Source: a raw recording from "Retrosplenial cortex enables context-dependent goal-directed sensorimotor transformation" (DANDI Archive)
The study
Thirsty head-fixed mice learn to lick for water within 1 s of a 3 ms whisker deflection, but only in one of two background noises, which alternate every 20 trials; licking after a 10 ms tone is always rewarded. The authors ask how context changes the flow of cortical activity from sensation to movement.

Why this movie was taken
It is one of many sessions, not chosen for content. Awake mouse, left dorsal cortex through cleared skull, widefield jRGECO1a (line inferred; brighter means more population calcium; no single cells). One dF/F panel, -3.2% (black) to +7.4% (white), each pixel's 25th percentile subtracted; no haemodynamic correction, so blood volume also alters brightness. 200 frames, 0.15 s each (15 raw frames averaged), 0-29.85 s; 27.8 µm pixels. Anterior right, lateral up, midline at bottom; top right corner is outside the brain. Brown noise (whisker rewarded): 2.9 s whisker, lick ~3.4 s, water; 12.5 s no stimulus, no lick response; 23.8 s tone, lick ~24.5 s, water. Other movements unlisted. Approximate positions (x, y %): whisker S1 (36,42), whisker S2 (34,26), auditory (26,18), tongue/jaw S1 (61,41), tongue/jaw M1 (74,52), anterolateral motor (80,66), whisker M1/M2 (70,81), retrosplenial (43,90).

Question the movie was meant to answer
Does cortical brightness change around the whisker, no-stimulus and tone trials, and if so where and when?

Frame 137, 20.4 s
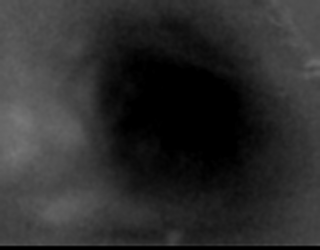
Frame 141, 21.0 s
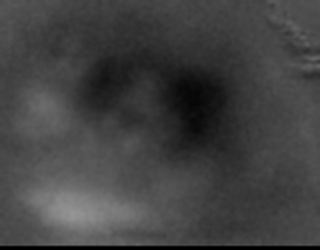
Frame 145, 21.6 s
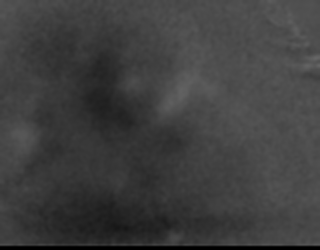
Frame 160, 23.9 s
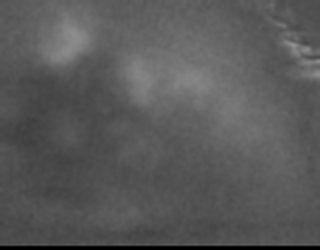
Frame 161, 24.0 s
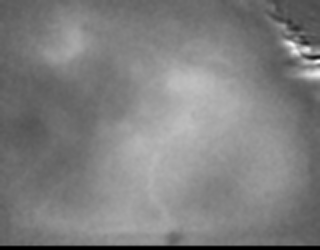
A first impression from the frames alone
Awake sensorimotor cortex twice goes from a local burst to near-regional quiet, then recovers from its posteromedial side. In the frames, a focus between whisker S1 and tongue/jaw S1 brightens (20.1 and 26.1 s), then within about 0.3 s a large region falls to or near the display floor. It clears with posteromedial cortex bright (21.0 and 26.9 s) while orofacial S1 stays low longest. No stimulus or lick is listed at either time. Blood volume is normally slower than these reversals. Inference: a cortical down state after a burst, by recruited inhibition or lost thalamic drive. Another candidate is the widespread cortical inhibition reported around awake hippocampal ripples, and a third is active suppression of orofacial cortex between trials. The repeated order (burst, quiet, posteromedial-first recovery) is the unusual part, but there are only two events.

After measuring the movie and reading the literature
Brief spontaneous dimming of awake sensorimotor cortex
In an awake mouse, large parts of sensory and motor cortex briefly dim and recover; similar fast dips occur in all five calcium movies checked but not in the one control, while the proposed order of burst, quiet and back-first recovery does not hold up.

The proposed order (burst, quiet, posteromedial-first recovery) did not survive testing. In one of the two events frontal motor cortex is already dark before the focus peaks, and both focal maxima are ordinary for the clip. Across 11 events in four calcium movies, neither a preceding focus nor a retrosplenial rebound exceeds circular-shift expectation; retrosplenial cortex is lower than expected afterwards. With a second event definition, 0 of 4 movies show either step above chance. Retrosplenial cortex is bright while orofacial S1 is still low in 2 of 2 main events, and one event in another recording of this mouse looks similar. These tests are small, so a weak mouse-specific order is not excluded.

The dimming itself is real. Twice, at 20.0-21.2 s and 26.4-26.9 s, up to 60% of the imaged cortex falls below -1.5% dF/F and recovers within about a second. The second starts about 2 s after a listed first lick, so it may not be independent of licking. Fast-in, fast-out dips in the cortex interior occur in 5 of 5 jRGECO1a movies and in 0 of 2 dark episodes of the single tdTomato movie. The places differ: frontoparietal in some, posterior in others.

What causes them is untested. Low-activity phases of quiet wakefulness, as known from awake recordings, are the likeliest reading. Against a distinct down state, bright excursions are as common as dark ones or commoner in all five calcium movies. Vessel-scale structure correlates weakly with dip area (0.22-0.40), so blood volume may contribute. The published ripple-linked deactivation is strongest in retrosplenial cortex, which fits poorly here.

Processing could shape the appearance. Averaging 15 raw frames blurs or aliases activity above 3.3 Hz; in a 10-frames-per-second movie this band holds 0-12% of S1 power but up to 40% of retrosplenial power. So averaging is unlikely to create the S1 dimming but could create or scramble the apparent retrosplenial order. Subtracting each pixel's 25th percentile sets where dark begins, the display clips the first dip, and a 30 s excerpt gives only two events.

The passages of the source paper that were read average activity around stimuli and correlate spontaneous activity in a quiet window; none describes these dips. The nearest paper opened is PMC5444901; only the pictured extent here is additional. Detection across the full 100 Hz session, with haemodynamic correction, pupil and spiking, would decide.

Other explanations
1. Travelling or rotating waves, some faster than the sampling can follow: 25%, overlapping with the main explanation. For: the dark area changes shape and centroid frame by frame, with rings and arcs; in the 10-frames/s movie, 5-40% of retrosplenial power above 0.4 Hz lies at 3.3-5 Hz in three of four trials. Against: there, S1 power at 3.3-5 Hz is only 0-12%; main detrended lag-1 autocorrelations are 0.57-0.79. No 100 Hz data here to separate them.
2. Haemodynamics, motion or bleaching: 5% as the main cause. For: weak vessel correlations above; tdTomato also darkens, to 74% of the interior; rec_16214011 frames 119-124 show dark vessels. Against: 0 of 2 tdTomato episodes are fast in and out or locally patterned.
3. Cortical deactivation around awake hippocampal ripples: 4%. Against: in PMC9876570 it is strongest and fastest in retrosplenial cortex. No hippocampal recording.
4. Active suppression of orofacial cortex between trials: 4%. For: dip 2 is about 2 s after a first lick. Against: dips also occur posteriorly and in 2 of 2 opened jRGECO1a clips with no lick response.
5. Inhibition recruited by a burst: 2%. Against: no excess burst.

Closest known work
Nearest: PMC5444901 (opened by keyword). Same: frequent up/down transitions in awake head-restrained mice in quiet wakefulness; interneurons change state in neurons about 2 mm away. Differs: patch-clamp of single cells, not images of extent.
PMC5401891 (opened by keyword). Same: mesoscale slow-wave motifs, including somatosensory to retrosplenial; its introduction cites local and global silent phases in awake rodents. Differs: voltage imaging from anaesthesia to awakening, depolarising waves.
PMC9876570 (opened by keyword). Same: awake, widespread, brief deactivation. Differs: ripple-locked, strongest in retrosplenial cortex.
PMC4686423 (not opened; abstract). Same: local slow waves with silence. Differs: optogenetically induced.
What is left as new: only the calcium picture of the dips' extent in these five clips; no new mechanism or order.

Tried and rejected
Tests run: duplicate frames (none); edge flicker (no relation); vein contrast (no reversal but weak positive correlations); shift nulls for burst and retrosplenial rebound under two event definitions (against the order); retrosplenial against tongue/jaw S1 lead-lag (no consistent lead); matched interior detector in six movies (a first version, a check, stopped on a script error after main); aliasing in the 10-frames/s movie.
Tests not possible: spikes, LFP, pupil, face video, haemodynamic correction, 100 Hz frames, more than one control movie.
Limits: thresholds are in dF/F, but indicators, baselines and floors (-2.3 to -3.6%) differ between movies. The laser dip in rec_16214014 is not a matched silencing control. Some events of a check, such as rec_16214011 frame 120, may be vascular. Areas in mm2 from a check are not used, because the display enlargement makes pixel size uncertain. Ten searches did not return this exact sequence.

